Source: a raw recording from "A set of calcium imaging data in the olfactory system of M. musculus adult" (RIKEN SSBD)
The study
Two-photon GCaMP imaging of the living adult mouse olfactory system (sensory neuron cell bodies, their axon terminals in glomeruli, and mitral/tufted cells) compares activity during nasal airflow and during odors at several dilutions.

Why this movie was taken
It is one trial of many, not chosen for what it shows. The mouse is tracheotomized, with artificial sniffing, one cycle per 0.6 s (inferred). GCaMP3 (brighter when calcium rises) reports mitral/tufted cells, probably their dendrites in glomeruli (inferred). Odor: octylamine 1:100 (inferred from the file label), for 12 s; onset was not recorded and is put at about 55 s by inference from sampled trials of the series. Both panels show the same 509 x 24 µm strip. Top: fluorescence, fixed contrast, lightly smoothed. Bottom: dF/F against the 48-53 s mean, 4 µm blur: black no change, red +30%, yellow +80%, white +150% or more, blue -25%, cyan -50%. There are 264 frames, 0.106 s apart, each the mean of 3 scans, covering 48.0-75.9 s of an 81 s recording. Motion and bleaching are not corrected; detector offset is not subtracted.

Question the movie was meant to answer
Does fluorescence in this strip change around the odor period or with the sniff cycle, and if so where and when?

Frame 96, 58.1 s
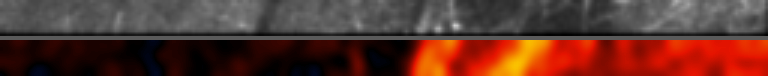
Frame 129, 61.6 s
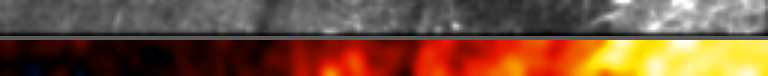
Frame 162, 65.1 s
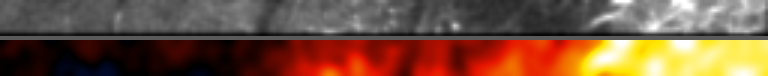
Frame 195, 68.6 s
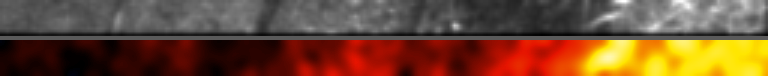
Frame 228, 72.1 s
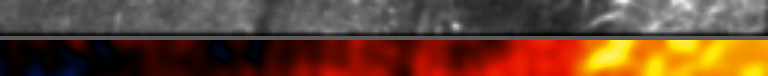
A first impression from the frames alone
Response pattern inside one dendrite group differs between rise and decay: the border branch is not ahead on the rise but dominates the decay. At 58.1-59.1 s the interior of the second group is at least as strongly activated as the border branch. During decay the order reverses: at 73-75.9 s the branch holds near +80-90% while the interior and the strip's end fall to about +40-50%. One shared calcium signal seen through a monotonic indicator should give the same ranking at matched mean levels, so saturation or low resting fluorescence alone does not easily explain a reversal. The branch may belong to a different cell type (mitral, tufted or external tufted), clear calcium more slowly, receive longer input, or lie in a neighbouring glomerulus. Slow axial drift toward the branch is the main non-biological alternative. The notes report that the branch outlasts the rest, but not the comparison with the rise.

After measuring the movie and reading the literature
A thin branch lags its neighbouring patch
In one mouse's smell centre, a thin nerve-cell branch beside a responding patch brightened about a second later than the patch and then kept more of its brightness, in 4 of 4 recordings of one smell; why it does so is untested.

What cannot be tested comes first. There is no z-stack, structural channel, cell tracing or second odor, so neither the cause nor the branch's parent glomerulus can be established. Everything concerns one branch in one mouse, seen in four trials of one odor.

The first reader said that a branch at the border of the second responding group is not ahead as the group brightens but dominates as it fades. In trial 16 the branch is level with or behind the interior at 58.0-59.2 s (0.36 against 0.41 dF/F) and far ahead after 73 s (1.83 against 0.68). But the crossing comes on the rise, at 59.2, 60.3, 61.3 and 61.9 s in trials 16, 18, 19 and 20, and the branch is already ahead at each peak. Early on it is below the interior in three of four trials and tied in one.

The loop itself holds in 4 of 4 trials. At equal interior brightness the branch is brighter on the way down by 31-42% of its peak. Thirty-nine interior tiles per trial never exceed 13%, and fifteen ROIs of the branch's own shape never exceed 8%.

It is mainly a lag. The branch reaches half-maximum 1.0-1.4 s late, and the interior smoothed over 2 s, or delayed by 1.5 s, describes it well. Persistence beyond that lag is clear only in trial 16, so 'outlasts' is largely a consequence.

Several measurements weaken a single-cell reading. The flanks also loop (22-25%), fading gradually into the group. Texture inside the group also differs between rise and decay (r 0.88-0.90, against 0.98-0.99 for split halves), which could mean further processes with their own timing or a slight focus change. Structure in the unresponsive half is nearly constant in three trials but falls to 0.90 in trial 20. A residual focus effect is possible, though it would have to repeat four times.

Could the processing have made it? The 4 µm blur mixes branch and interior in the colour panel and shrinks the difference; I used the gray panel. Averaging three scans (0.106 s) is too short to create a one-second lag. The missing offset correction changes dF/F, not a loop in raw dF. Light smoothing can spread the branch into its flanks. The excerpt ends before full recovery, so complete decay is unseen.

The likeliest inference is a mitral/tufted cell responding later than its neighbours; slower calcium handling and a neighbouring glomerulus remain open. Cells sharing a glomerulus already are known to differ in timing (PMC6597857; PMC5890244), while one described dendrite was near-synchronous with its glomerulus (PMC8059884). Only the seconds-long scale is left as new. The source paper could not be read.

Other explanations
- Axial (focus) shift during the response, about 10%. For: no z reference; interior texture rise-late r 0.88-0.90; trial 20 left-half structure correlation falls to 0.896 (rise-late). Against: left-half rise-late correlation 0.970-0.978 in 3 of 4 trials (baseline halves 0.988-0.991); branch width 6-8 px throughout; same loop in 4 of 4 trials from a fresh baseline.
- In-plane drift, under 3%. Measured at most 0.4 px x, 0.05 px y; an imposed 0.4 px x shift moves the index by at most 0.03. An imposed 1 px y shift cuts it to 0.14 in trial 20, but such a shift was not measured.
- Saturation, low F0, offset: they enlarge the dF/F ranking but cannot make a loop in raw dF; fewer than 0.1% of gray values saturated. About 2%.
- Spill-over of the early first group, under 5%. It leads rather than lags and has fallen to 0.35-0.49 of its early level after 73 s; flank subtraction enlarges the loop. The flanks' own loop is not explained by it.
- Same drive, slower calcium handling in a thicker process: about 20%, consistent with the 2 s filter.
- Border zone or neighbouring glomerulus with later input: about 30%, overlapping the different-cell reading; supported by the border position and the graded index.

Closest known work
Nearest: PMC6597857 (passages opened). Two-photon GCaMP6f with artificial inhalation; sister superficial tufted cells of one glomerulus differ from each other and from the glomerular signal in rise time and duration (Fig 7E-H, from caption). Same: timing differs among cells of one glomerular unit. Differs: per-inhalation scale (onset SD about 45 ms), somata, many cells. Left as new: only the seconds-long scale of the lag during a slowly building response, in one dendrite-like branch of unproven parent glomerulus.
PMC5890244 (passages opened): sister M72 mitral/tufted cells are temporally diverse to most ligands; spikes, first sniff.
PMC8059884 (passages opened): partly contrary; in the example described a second tufted cell's primary dendrite was near-synchronous with its glomerulus, somata slightly slower.
PMC6175855 (passages opened): single glomerulus neuropil and mitral cells; no such lag in what I read.
PMC6397951, PMC3610170 (abstract openings only): related timing studies.

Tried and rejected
- Instantaneous monotonic nonlinearity: rejected by opposed rise and decay paths in 4 of 4 trials.
- ROI shape or size: rejected by same-shaped interior ROIs, max 0.081 over four trials.
- Flank-subtracted control ROIs in the interior: only 2-5 per trial had enough signal and they scatter widely (-1.28 to +0.28), so they are no useful control for the subtracted index; I rely on the unsubtracted one.
- Smoothing and level window: index stays 0.26-0.46.
- First-group spill-over: not supported.
- Delay versus slow filter: not separable.
- Fast residual correlation as a tracer of one cell: spreads into the flanks, so inconclusive.
- Withdrawn: that the effect is confined to the branch, and that it independently outlasts the interior in all trials.

